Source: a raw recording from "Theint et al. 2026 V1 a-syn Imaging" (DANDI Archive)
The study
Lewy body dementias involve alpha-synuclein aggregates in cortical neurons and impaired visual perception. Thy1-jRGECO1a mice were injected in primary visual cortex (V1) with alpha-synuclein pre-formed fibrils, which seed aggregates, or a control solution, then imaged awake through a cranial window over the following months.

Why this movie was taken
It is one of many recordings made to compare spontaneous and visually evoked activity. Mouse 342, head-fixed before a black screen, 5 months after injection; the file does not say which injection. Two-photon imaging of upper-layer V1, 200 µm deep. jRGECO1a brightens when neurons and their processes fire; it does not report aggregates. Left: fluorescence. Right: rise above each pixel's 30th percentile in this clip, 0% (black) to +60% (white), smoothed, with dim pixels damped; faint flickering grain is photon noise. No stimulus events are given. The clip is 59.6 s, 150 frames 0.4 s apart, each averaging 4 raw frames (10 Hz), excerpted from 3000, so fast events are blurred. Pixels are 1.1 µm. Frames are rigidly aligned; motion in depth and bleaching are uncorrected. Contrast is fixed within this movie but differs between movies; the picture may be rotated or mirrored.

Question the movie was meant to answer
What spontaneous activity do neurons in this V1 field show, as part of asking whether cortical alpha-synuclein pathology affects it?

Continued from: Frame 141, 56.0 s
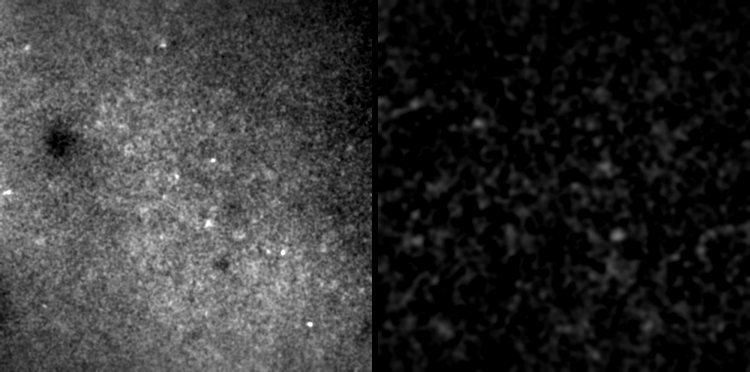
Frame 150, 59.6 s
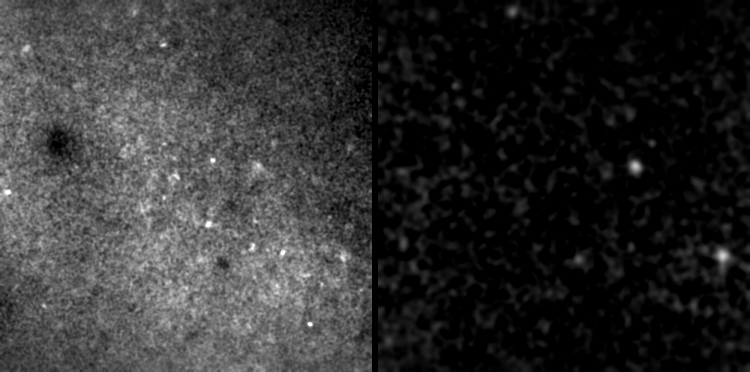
The network runs through one more shared episode, falls nearly silent, then ends with sparse firing. A lower-field neuron jumps to intense signal at 57.2 s, as a burst of spikes would produce, while a broader patch roughly 100 µm away brightens with the surrounding neuropil, perhaps from clustered dendrites or a soma out of focus. By 57.6 s both persist and other separated sites join, including a lower-field cell toward the vessel side. That cell is still bright at 58.4 s, when the first has cleared, so it fires later or longer. Most fixed points stay compact and the vessel gap changes little, favouring shared drive over movement.

After near silence at 59.2 s, two distant sites, about 140 µm apart, jump to strong signal at 59.6 s with the neuropil still quiet, so cells can fire without a field-wide rise.

Over the minute, firing is sparse and shifting, with intermittent shared episodes. Without the injection identity or a comparison, nothing here can be attributed to alpha-synuclein.

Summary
Excitatory neurons in layer 2/3 of V1 spike when recurrent, thalamic or state-dependent input depolarises them. Calcium enters, jRGECO1a brightens, and the signal fades as calcium is cleared, halving in about 0.11-0.18 s in Thy1-jRGECO1a mice (PMC6181368). Over the minute, small, changing groups of neurons fire briefly against a mostly quiet background: a few compact sites are raised at 0.0 s, others at 20.4 s, and two distant ones at 59.6 s. Intermittently, neuropil rises across the field, by about 19% at 30.8 s, 10% at 7.2 s, 9% at 24.0 and 34.0 s and 7% at 28.0 s, usually with several separated cells but at 28.0 s with hardly any. Shared recurrent drive or arousal probably causes this. The rises often collapse within 0.4 s and give way to lulls, for example at 17.2, 31.6 and 59.2 s. Some neurons outlast their neighbours: a lower-field cell, weakly raised at 30.4 s, intense at 30.8 s and nearly quiet by 32.0 s, fires again at 34.0 s, strengthens at 34.4 s as the neuropil falls, and bursts again at 37.2 and 41.2-41.6 s. The tissue stays closely in register and focus, so movement explains little; small depth shifts are possible around 23.2, 31.2-31.6 and 56.0 s.

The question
This movie answers the question partly. It shows that neurons in this field are spontaneously active: firing is sparse, its membership shifts, some sites recur many times, and shared episodes alternate with lulls (7.2, 30.8 and 34.0 s, against 17.2 and 59.2 s). Local signals that rise while the neuropil falls or stays quiet, as at 34.4 and 59.6 s, are the firmest evidence for cell firing. The broad episodes are probably real activity too, since the fine structure holds still and the sensor-free vessel stays dark through the largest one; what drives them is not recorded. Whether alpha-synuclein pathology affects this activity is not answered at all: the injection is unknown, aggregates are not visible, and there is no known control. Other mice and other sessions of this mouse also show irregular field-wide rises, but their injections are unlabelled as well. In another fibril-seeding model, layer 2/3 neurons of somatosensory cortex were more active and more synchronous (PMC8643497), so rates and synchrony are what to compare once groups are known.

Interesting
1. Some neurons fire repeatedly. The lower-field cell of 30.4-34.4 s is also active at 18.8-19.6, 24.0, 37.2 and 41.2-41.6 s, and a central cell at 2.0, 19.2, 24.0, 25.2 and 34.0 s. They may form a more excitable or strongly connected subset. Confidence is high for recurrence and low for the cause. Tracking somata through the full recording, with shuffled event times, would test it.

2. Neuropil activity is partly separable from cell firing: at 42.8 and 50.8 s it rises in only part of the field, at 28.0 s it rises with few cells, and at 59.6 s cells are active while it is quiet. Input may be locally organised, and apical dendrites of layer 5 cells, which express more sensor in these lines (PMC6181368), may add to it. Confidence is moderate for the separation and low for the source. Volumetric imaging with pupil and running measurements, plus axon-specific sensors, could separate local input, deeper cells and arousal.

3. Several very bright compact points stay bright without showing activity, as at 20.4 and 59.6 s. They could be sensor trapped in lysosomes, which is reported in Thy1-jRGECO1a lines (PMC6181368), or lipofuscin. Confidence is moderate that they are not firing and low for their identity in this mouse. Spectral imaging, then histology for lysosomes and phosphorylated alpha-synuclein, would test this.

